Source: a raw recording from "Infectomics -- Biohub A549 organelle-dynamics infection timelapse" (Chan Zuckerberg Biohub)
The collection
Live A549 human lung adenocarcinoma cells were imaged in 3D over time on Mantis, a combined label-free and light-sheet fluorescence microscope, under three conditions: uninfected, dengue virus (MOI 5) and Zika virus (MOI 5). Each condition has 81 fields from one well.

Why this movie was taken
It is one field of the dengue well, B3, and was not chosen for what it shows, so it may be uneventful. Left panel: fluorescence, green = CAAX-mScarlet (plasma membrane), magenta = H2B-IFP (nucleus). Right panel: label-free phase of the same field, one plane. No channel reports which cells are infected. There are 11 frames, 120 min apart, from 5 h to 25 h after infection, taking the archive's 'hours post perturbation' as the first frame; 0.260 µm per pixel. The fluorescence is a projection that may not span the cells' whole depth, reduced in size and shown with gamma 0.7 and fixed contrast; the brightest parts can saturate. Bleaching, drift and focus were not corrected. Fields of one well can overlap and are not independent replicates.

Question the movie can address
How do the shape, membrane, nuclei, number and label-free appearance of cells in a dengue-exposed well change, if at all, over this period?

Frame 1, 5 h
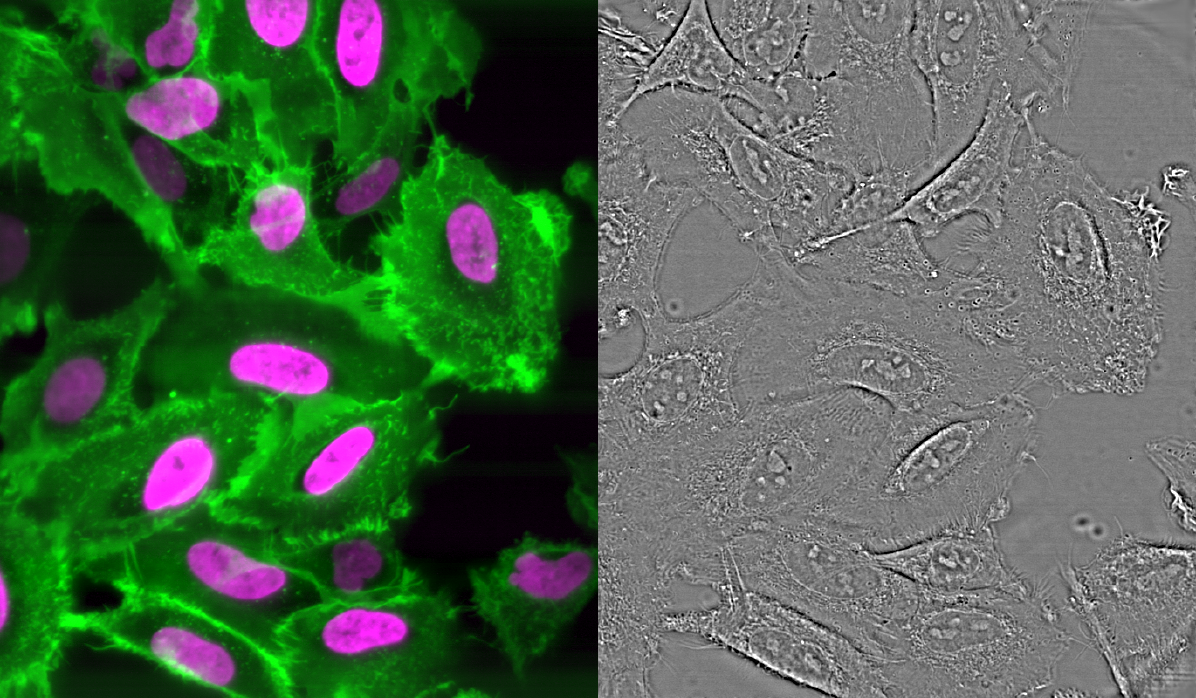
These are A549 cells, a lung adenocarcinoma line that grows as a spreading, motile epithelial sheet. The prenylated CAAX tag anchors mScarlet to the inner face of the plasma membrane, so it reports cell outline and protrusions; H2B-IFP sits in chromatin and reports nuclear shape, mitosis or death. In other work, dengue virus enters by endocytosis, fuses from acidified endosomes, and translates and copies its RNA on remodelled ER, with new virions usually released from around half a day onward. The experiment asks whether that cytoplasmic programme alters the host's architecture, division or survival.

At 5 h the cells look healthy and adherent. They are flat and spread, overlap their neighbours, and border open substrate where they could still migrate. CAAX marks short surface projections, probably microvilli or small ruffles, along with fine filopodia or retraction fibres bridging cells. All the roughly twenty nuclei appear to be in interphase, mostly smooth ovals with dark, H2B-poor patches that match the nucleoli seen in phase; a few are indented or creased. Phase-dense granules, probably organelles and vesicles, cluster around nuclei. Marker brightness differs widely between cells, most likely from uneven transgene expression. Nothing here identifies an infected cell, as expected this early, so this frame serves as the baseline.

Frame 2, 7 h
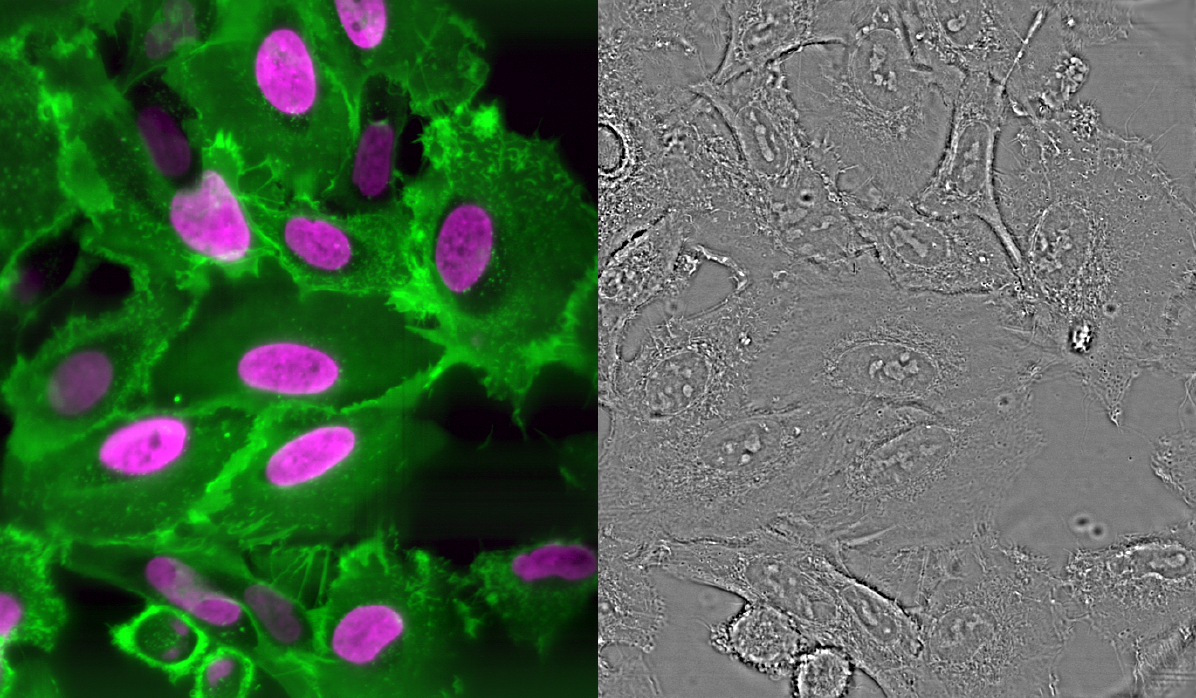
The epithelium keeps remodelling, and one cell has probably divided. Near the lower left, where a spread, bright-edged cell lay at 5 h, two small rounded cells now sit side by side, each ringed by strong CAAX signal and standing out as a raised, granular body in phase. The flat cell beside them still has its own intact nucleus. The division itself, if there was one, fell between frames. Their chromatin is unusual: one holds two small H2B bodies, the other a single curved mass, and together these cover far less area than the nucleus that was here. Newly forming, lobed daughter nuclei lying mostly beyond the projected depth could give this, but so could chromatin fragments in dying cells. The test is whether they flatten.

Elsewhere the cells migrate. The spindle-shaped cell with the faint nucleus has swung round and squeezed between its neighbours, while the large cell beside it has lost its ruffled outer border and spread thinly over bare substrate. The central cells stay flat and well attached, with prominent nucleoli. Any viral replication under way is not yet visible in cell architecture.

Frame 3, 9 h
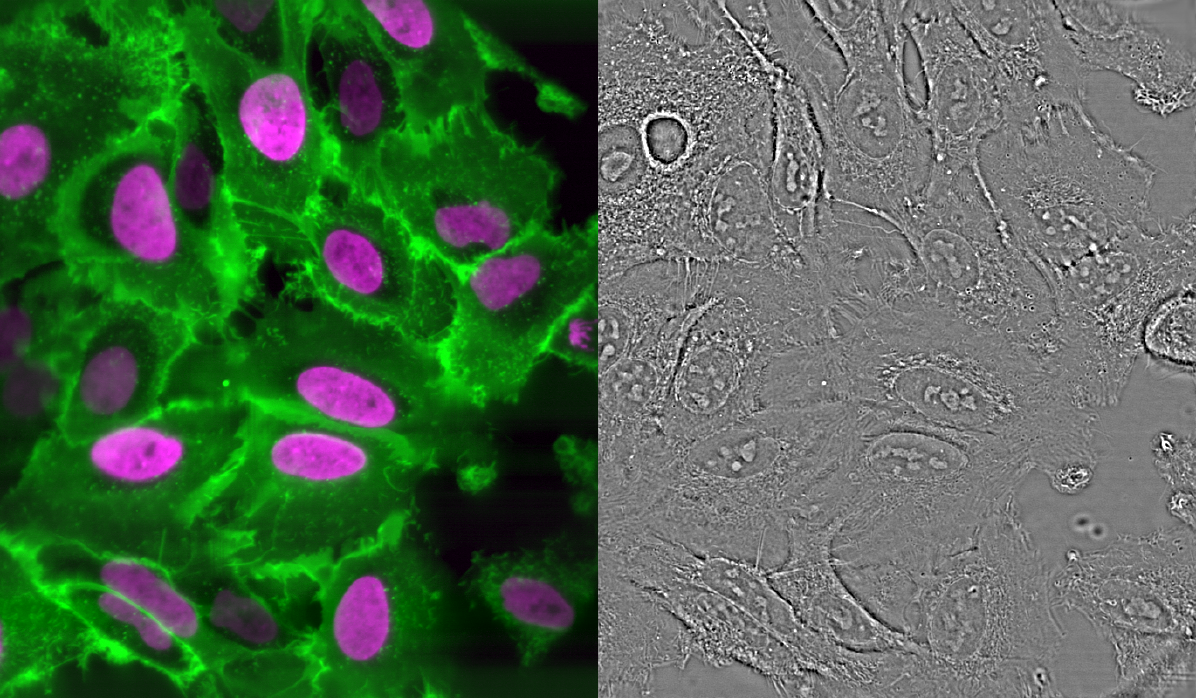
The sheet is still proliferating. The large cell at the right, which had one big oval nucleus at 7 h, has probably divided: two smaller nuclei of similar H2B brightness now face each other across a new boundary, visible in phase, in cells already flat and attached. Below them, at the field edge, a cell has rounded up with compact, ragged-edged H2B, probably entering mitosis, though it is cut off. At lower left the two rounded cells are gone. The larger, older nucleus there has a new close neighbour: a narrow, waisted nucleus in a flat cell behind a strong CAAX border, just where the rounded cells lay. One of them has probably respread, which favours division over death; the other is unaccounted for and may have detached or left the field.

Cells also pull apart while staying tethered: small gaps have opened in the upper centre, spanned by long CAAX fibres, probably retraction fibres. The formerly notched nucleus nearby now looks smooth, suggesting it was squeezed rather than damaged. A granular cell at upper left contains a large phase-ringed body, probably a vacuole or engulfed material; part of it was already visible at 7 h, so it is no clear infection sign.

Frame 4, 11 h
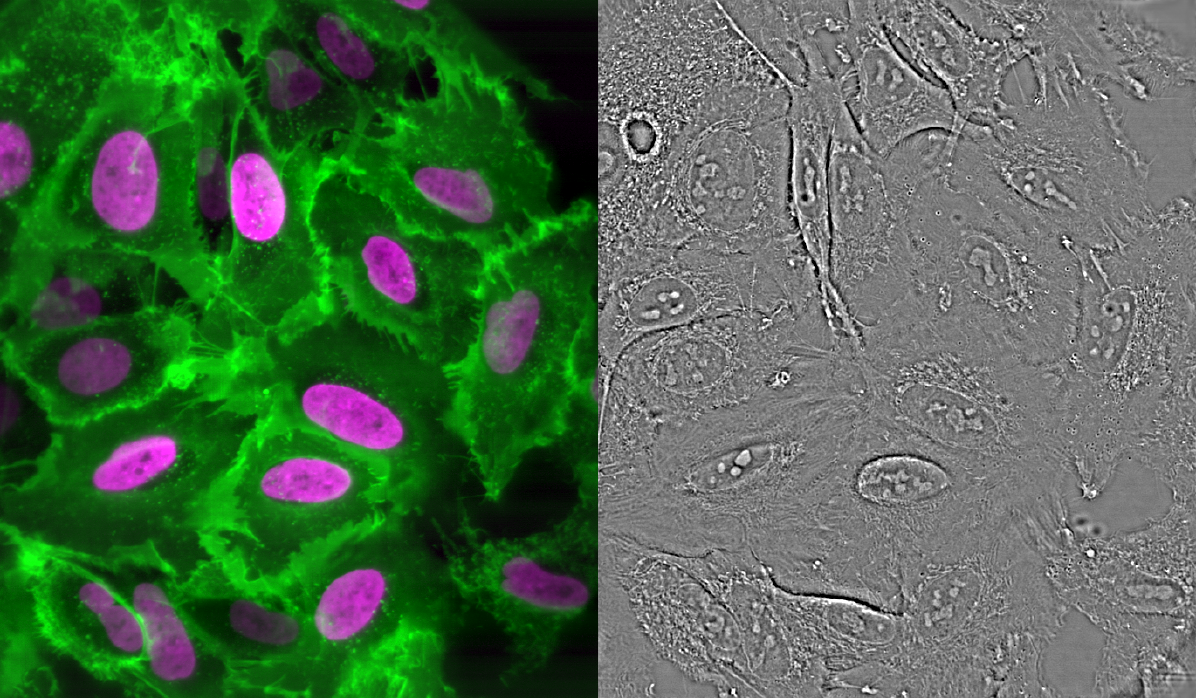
The epithelium is still behaving as a motile, proliferative sheet. The two right-hand nuclei I read as daughters have moved well apart, with a strong CAAX border between their cells, which supports a completed division. The lower one has advanced over previously bare substrate, its trailing or leading tip now a narrow point. The apposed pair at lower left also sits apart across a bright membrane border, both flat and attached. The waisted nucleus therefore belongs to a living, respread cell, although its link to the rounded cells remains unproven.

Migration also closes the upper-centre gaps: the cell with the brightest nucleus has moved down into them, behind a broad lamella that overlaps its neighbours. On its left a second faint-nucleus cell, not the spindle that swung round at 7 h, is squeezed into a thin, phase-edged spindle. Farther left, CAAX fibres cross a dark area that looks like a gap, but phase shows continuous cytoplasm there and a dim nucleus with nucleoli at its far end, so a low-CAAX cell probably occupies it. The ringed body at upper left looks smaller, from shrinkage or a change in focal plane.

The rounded cell at the edge has gone from view, so its fate is unknown. No nucleus here is clearly condensed or fragmented; infection, if present, has not visibly impaired adhesion or movement.

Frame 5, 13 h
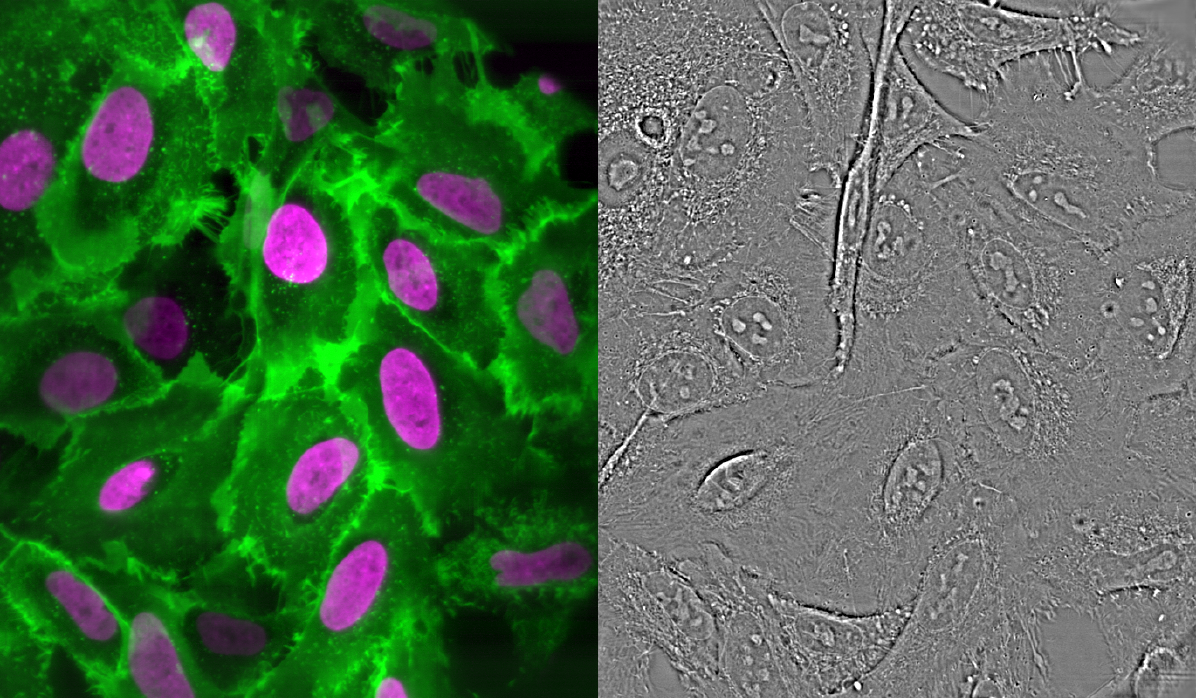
The epithelium is still rearranging by migration, and nothing yet looks like virus-driven damage. The brightest-nucleus cell has pushed on toward the central pair, while those two cells have turned: their nuclei swing from nearly crosswise to steep, and broad CAAX-rich overlaps now separate them. This probably reflects nuclei following the cytoskeleton as each cell changes its direction of spread. The faint-nucleus cell stays a thin, tall spindle beside them.

The low-CAAX cell to the left has moved inward: its dim, round nucleus now lies within the dark area, and phase shows clear nucleoli and surrounding granules. Little CAAX here means weak expression of the marker, not missing cytoplasm.

The lower-left pair has drifted farther apart, supporting two independent, viable cells. Just above them, one nucleus looks shorter in H2B with a ragged end, though phase still shows an oval; folding, early condensation or clipping by the projection are all possible. A small H2B body at the upper right is equally ambiguous. Both need following.

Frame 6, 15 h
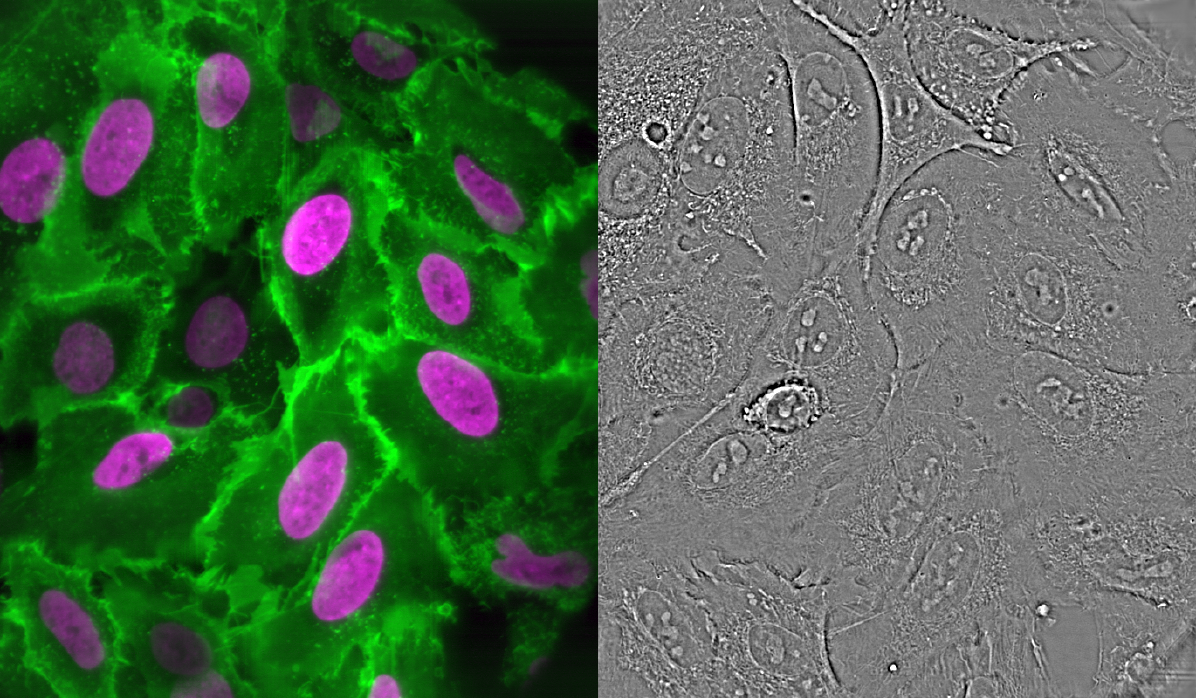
One cell now stands out from the flat sheet. A small rounded cell, raised and granular in phase and ringed by CAAX, sits beside the low-CAAX cell, with a long process still tethering it toward the left edge. The thin spindle with the faint nucleus has left its former place, so it may have slid down and contracted here, but a new arrival is also possible. Its small, dim H2B shows no mitotic chromosomes or fragments, favouring retraction, from stress or during migration, over division or advanced death. One such cell does not show a viral effect.

The neighbours keep exchanging positions: the central pair's broad CAAX overlaps have resolved into narrower, spiky borders, and the low-CAAX cell has moved inward. The ragged nucleus beside the rounded cell is again nearly oval, with clear nucleoli, so condensation looks unlikely. The small upper-right H2B body is gone, its fate unknown. The elongated lower-right nucleus has become more deeply notched, probably from mechanical folding.

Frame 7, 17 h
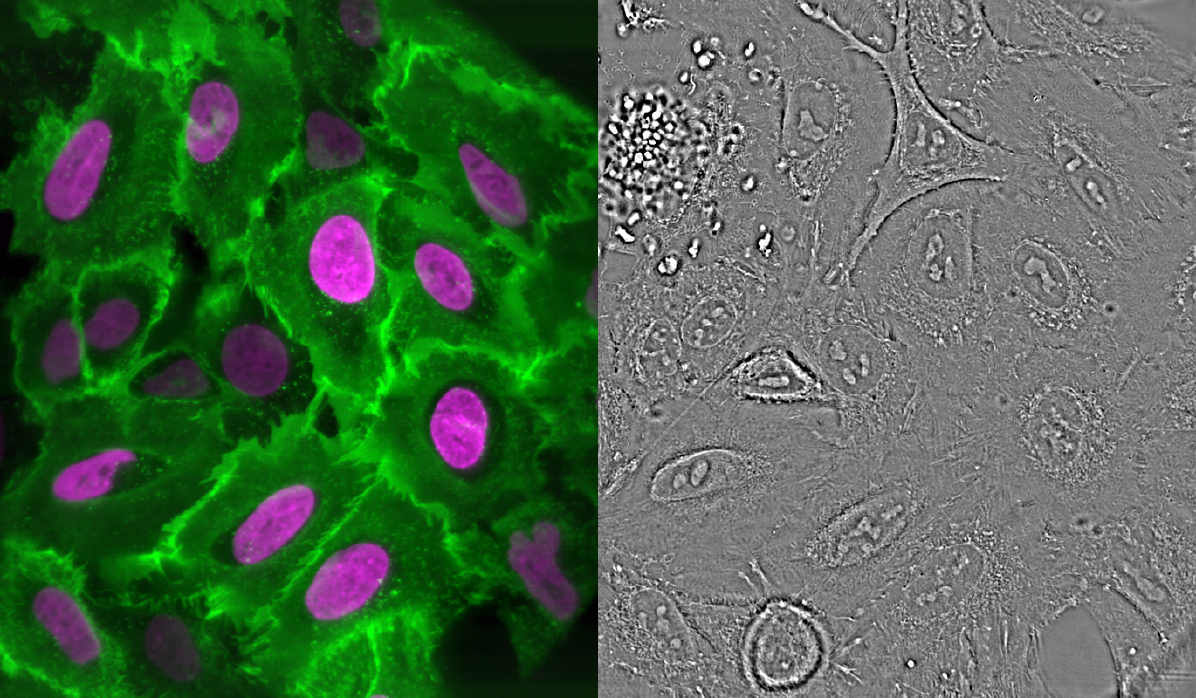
The sheet is still dividing, while disruption has appeared at upper left. On the left, where one cell's finely textured nucleus lay without clear nucleoli in phase at 15 h, two smaller nuclei of similar H2B brightness now face each other across a CAAX-rich border, each with re-formed nucleoli; this is probably a mitosis completed between frames. The lower central-right cell may follow: its nucleus has shrunk by about a quarter in area and brightened relative to its neighbours, and phase no longer resolves its nucleoli, as in early prophase.

At upper left, coarse refractile bodies with scattered vesicles cover the region of the long-granular cell, whose nucleus at the left edge has gone from view. That cell may have died, but dead material settling from above or migration out of field is possible; the adjacent nucleus stays smooth. Nothing ties this to dengue.

The small rounded cell has spread into a triangle, so its retraction was reversible. At lower left a cell has rounded up on radiating retraction fibres. The dim, flat nucleus at the same place is unchanged, so the rounded body probably belongs to a neighbour lying above it, with its chromatin beyond the projected depth. Mitotic rounding fits best; retraction is possible.

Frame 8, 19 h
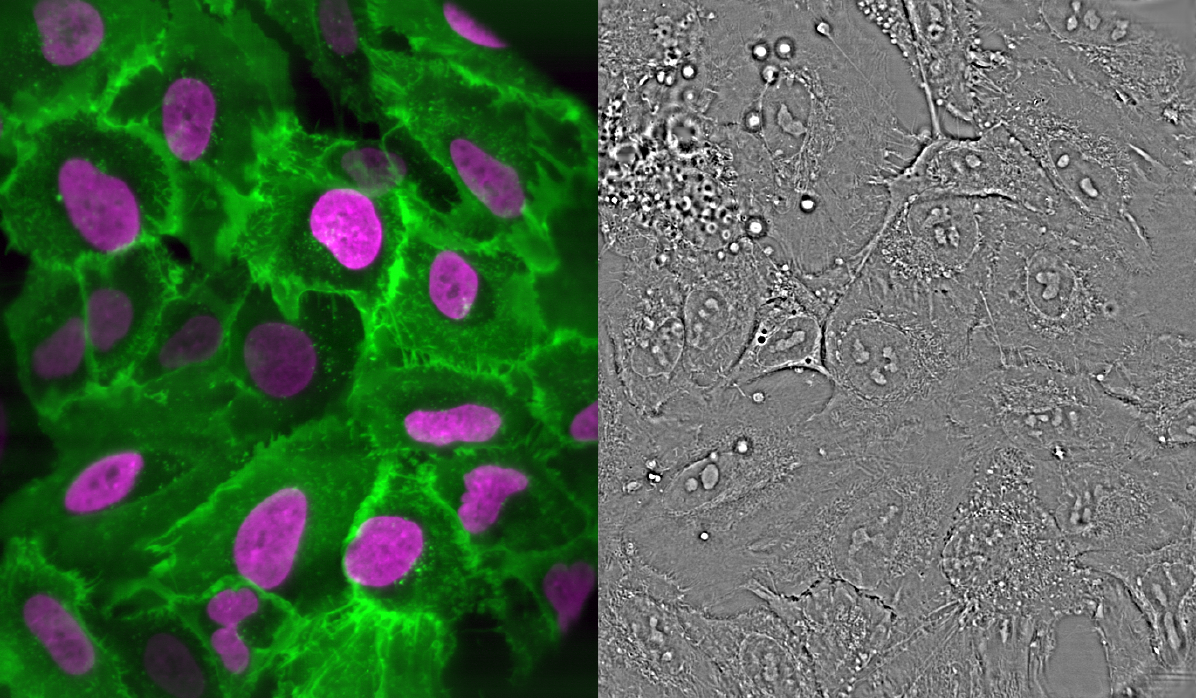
The epithelium is still completing divisions. Where the lower central-right cell had a compact, bright nucleus without visible nucleoli at 17 h, two lobed nuclei of similar H2B brightness now lie in flat cells with re-formed nucleoli, so it probably did enter mitosis. Irregular outlines are common in newly reassembled nuclei, and any infection has not stopped division here.

The dim lower-left nucleus is still there and flat, as expected if the rounded cell lay above it. A small spread cell with bright, lobed H2B now sits alongside, either that cell resettled, perhaps after an abnormal or very recent division, or a new arrival.

The brightest-nucleus cell has withdrawn its lower lamella, and the low-CAAX cell occupies the exposed area. At upper left, refractile bodies have dispersed over a cell with a smooth, intact nucleus, favouring debris on living cells. The sharpest change is in the lower-central cell, whose cytoplasm has filled with phase-dense granules within two hours; the coarse-textured area around its nucleus has grown about fourfold, to roughly 2,000 µm². Its nucleus is intact. Rapid vesicle, lysosome or lipid accumulation could do this, and none is specific to dengue.

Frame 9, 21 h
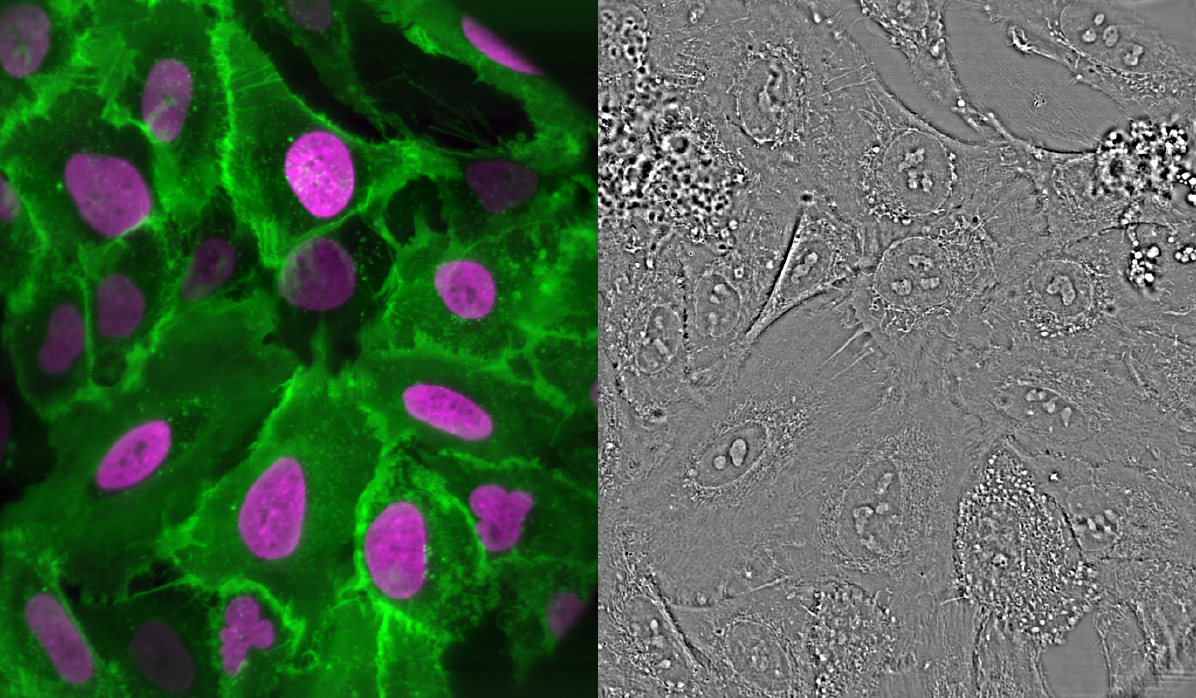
The sheet is still loosening and rearranging. The brightest-nucleus cell has reversed course, moving up and away from the centre behind a tensed, CAAX-rich edge, and the low-CAAX cell has followed into the space it left. Above them, a gap of bare substrate has widened, crossed by probable retraction fibres as neighbours pulled back.

At the right edge, clumps of coarse refractile bodies now cover a dim nucleus, and the elongated, brighter nucleus previously there is not identifiable. A death nearby is plausible, but migration or settled debris could also explain it, and no condensed H2B is visible.

The recent central-right daughters differ: one nucleus has smoothed into an oval, while the other remains three-lobed, perhaps from uneven chromosome segregation. The small lower-left nucleus is also more lobed, in a granular cell, so abnormal division or early degeneration remain possible. The granular lower-central cell remains as densely filled as at 19 h, over about the same area, around a smooth nucleus, so the change is sustained and not a passing state. Organelle crowding or vesicle build-up could explain it. This may be stress, but infection cannot be assigned.

